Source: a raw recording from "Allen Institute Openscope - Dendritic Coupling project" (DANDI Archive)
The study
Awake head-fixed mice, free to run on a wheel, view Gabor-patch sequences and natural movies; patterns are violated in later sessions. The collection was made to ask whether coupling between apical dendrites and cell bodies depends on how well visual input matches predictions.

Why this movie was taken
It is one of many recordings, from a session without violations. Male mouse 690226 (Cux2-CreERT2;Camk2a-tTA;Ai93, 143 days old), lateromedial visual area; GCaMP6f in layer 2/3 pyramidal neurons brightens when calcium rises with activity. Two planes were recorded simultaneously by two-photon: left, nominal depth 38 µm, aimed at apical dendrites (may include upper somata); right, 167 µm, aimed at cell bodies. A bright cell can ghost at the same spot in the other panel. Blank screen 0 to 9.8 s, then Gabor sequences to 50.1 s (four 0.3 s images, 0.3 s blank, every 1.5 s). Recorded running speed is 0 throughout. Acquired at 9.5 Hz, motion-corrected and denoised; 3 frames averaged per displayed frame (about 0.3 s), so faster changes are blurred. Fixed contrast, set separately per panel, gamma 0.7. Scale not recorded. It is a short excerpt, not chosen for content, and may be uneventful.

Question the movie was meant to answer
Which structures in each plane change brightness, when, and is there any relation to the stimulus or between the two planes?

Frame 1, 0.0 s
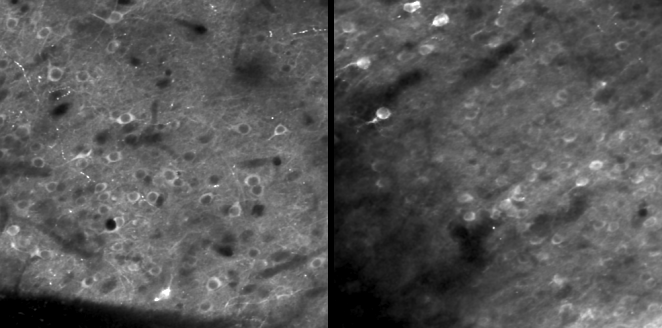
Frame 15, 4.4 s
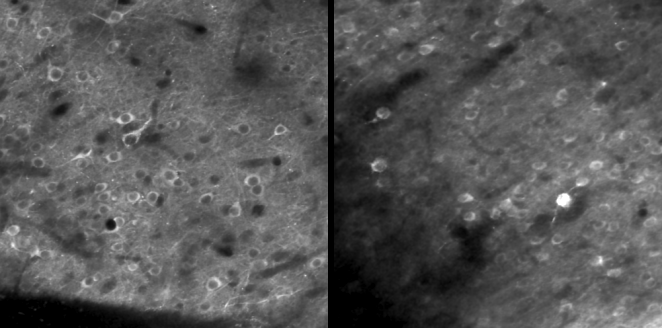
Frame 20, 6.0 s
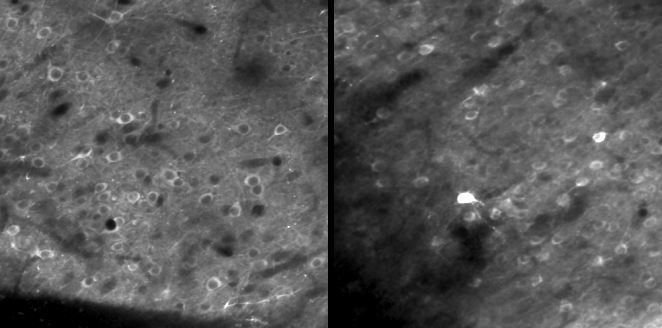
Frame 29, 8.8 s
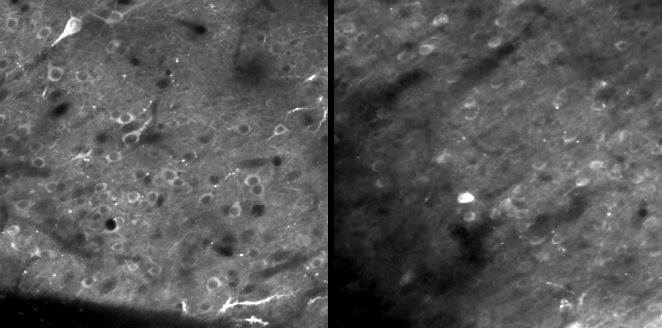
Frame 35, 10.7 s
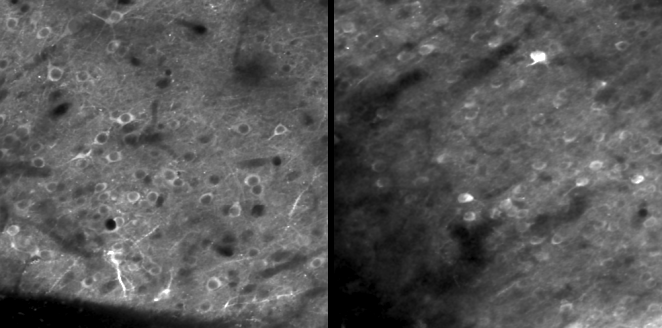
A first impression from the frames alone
A deep bouton-like punctum seems to be active with a laterally distant beaded strand in the shallow plane. Seen: the punctum stands out at about 0.0, 2.8, 17.0, 18.6, 29.9 and 44.1 s. The shallow strand is also lit, or starting to light, at these times. Both are weak or absent in most other sheet frames. At 8.5-8.8 s many other deep puncta are lit but this one is not conspicuous. The match is imperfect: the punctum is also visible at 32.8 s, when the strand is weak. The two sites lie at different lateral positions, so same-spot ghosting does not explain the match. Inference: one axon, or axons of one cell or co-active cells, may pass through both planes. This would be a repeated cross-plane relation that the notes missed, and it would be axonal rather than dendrite-soma coupling. The match was made by eye on selected frames and found after the fact.

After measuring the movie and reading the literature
One nerve fibre probably seen at two depths
In the visual cortex of one awake mouse, 17 tiny bright spots in two imaging planes nominally about 130 micrometres apart brighten together almost perfectly, most likely because they are swellings on one branching nerve fibre; most were found again in a recording from one day earlier, but 26 days later mainly those in the deeper plane were.

What is missing comes first: no one has traced this fibre between the planes, and the full session was not available. That one axon links the spots is therefore an inference.

What is seen is firm. The deep punctum and the shallow strand correlate at r = 0.97 with no lag, against at most 0.35 for shifted controls. They share 8 of 8 visible events, including the one at about 32 s that the first reader took as a mismatch. They belong to a group of 17 puncta, 6 deep and 11 shallow, some strung like beads. Because a group chosen by correlation will correlate, I selected puncta on half of the clip and tested the other half. Of the selected shallow puncta, 11 of 12 and 10 of 11 stayed above 0.7; of the deep ones, 7 of 7 both times. At most 1% of unselected puncta did. None of 47 time-shifted seeds found a comparable partner in either plane.

The raw-data handling cannot easily produce this. Crosstalk links the same spot in the two panels, and is weak here. Denoising and averaging may raise correlations, but the cross-plane link also appears in a recording 26 days later that was not denoised. The excerpt is 50 s long, which limits event numbers.

The group recurs in 2 of 2 other movies of this mouse. One day earlier, seeding only the shallow strand recovers 4 of 6 deep and 5 of 7 other shallow sites above 0.7. Twenty-six days later 5 of 5 further deep sites remain coordinated but only 2 of 11 shallow sites are above control. The shallow plane was nominally 9 um different, so this does not show bouton loss.

The likely biology is a pyramidal-cell axon branching through both depths (about 85%). The main rival is several axons firing together. Five of 4,227 soma-scale pairs reach 0.87, some far apart at 0.93, but those distant pairs rest on 1-2 events. Among structures with at least 4 events, 1 of 349 pairs does, apparently two pieces of dendrite. No visible cell body matches the group, and individual boutons vary (R2 0.80-0.95), so bouton-specific signals are not excluded. No stimulus locking was found.

Other movies contain co-active cross-plane groups, clearly above shuffles in 3 of 5, but I did not establish that these are axons.

No source paper was found. The nearest opened paper, PMC12488484, already takes highly correlated axons to be one neuron. What is left as new is this example in two-plane dendrite-soma data, and an untested caution that such signals could imitate dendrite-soma coupling.

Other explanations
(1) Two or more axons of cells firing together: about 12%. For: a few distant soma-scale pairs reach 0.87-0.93; one short excerpt; no tracing. Against: those pairs have 1-2 events, this group 8; the grouping holds in split halves and one day earlier.
(2) Crosstalk: under 1%. Same-spot slopes at most 0.10; it cannot link different positions.
(3) Denoising or frame averaging as the source: under 1% for the grouping, though both could raise r and hide lags or single-bouton events. Against: in the 26-day recording, not denoised by the record (8 frames averaged, light smoothing), deep pairs are at 0.83-0.91 and two shallow puncta chosen on one half predict the other at 0.96 and 0.94.
(4) Motion, laser or arousal shared by all puncta: under 1%. Random puncta have median r near 0.
(5) Shared visual drive only: about 1%. Events occur on the blank screen; phase locking to the 1.5 s cycle is at the 81st percentile of shifts; mean activity is lower in Gabors (-0.09) than in the 9.8 s blank (0.34). One clip cannot exclude visual tuning.
(6) Dendrite of an imaged soma: about 1%. No matching soma; isolated beads.

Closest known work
Nearest: PMC12488484 (opened, passages read), corticostriatal boutons. Same: boutons grouped by axon, axon pairs with r > 0.7 (about 4%) taken as probably one neuron, imaging over days. Differs: striatum and a motor task; it reports frequent bouton-specific events; the passages read do not describe simultaneous depths. PMC5938399 (opened, passages read): layer 2/3 barrel cells have extensive local axon in layers 2/3 and 5; anatomy only, another area. PMC5792425 (opened, passages read): bouton sizes in mouse visual cortex over days, with separate cell calcium imaging; no cross-plane bouton activity. PMC10192216 and PMC10860604 (opened, word search only): related mouse-line recordings of somata and dendrites. Abstract only, not opened: PMC6338462, PMC6664352. Left as new: this example in this two-plane dataset, not a new principle.

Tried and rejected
Loose clustering in main: 742 pairs at r > 0.7 against 168 in shuffles, so sparse events often align by chance; strict clustering leaves 3 groups against 0.05, of which only this one was examined closely. Some strict groups in other movies may include dendrite pieces. The first day-earlier test, taking the most variable pixel near each site, gave a deep-deep median of 0.03 and cross-plane 0.33, because it can pick a neighbouring bouton; the replacement takes the local maximum of a seeded map at predicted and control sites. It was adopted after seeing that failure, and still leaves deep sites at 0.36 and 0.39 and shallow sites at 0.28 and 0.41. Against punctum-only controls, 5 of 6 deep and 6 of 7 shallow exceed the 95th percentile; those controls still contain members of this group. The deep-to-shallow r of 0.96 at 26 days used five shallow puncta selected on the same data; selecting on halves leaves two. One of 11 selected shallow puncta fell to r = -0.35 on the other half, one of 12 to 0.62. Excess of deep puncta with at least 3 distant partners: 32 against 23.8 by shuffle in 15984748, not convincing; 42 against 14.1 in 15984940, modest. Parent soma and stimulus locking: not found. Depth-dependent event scaling: not claimed.

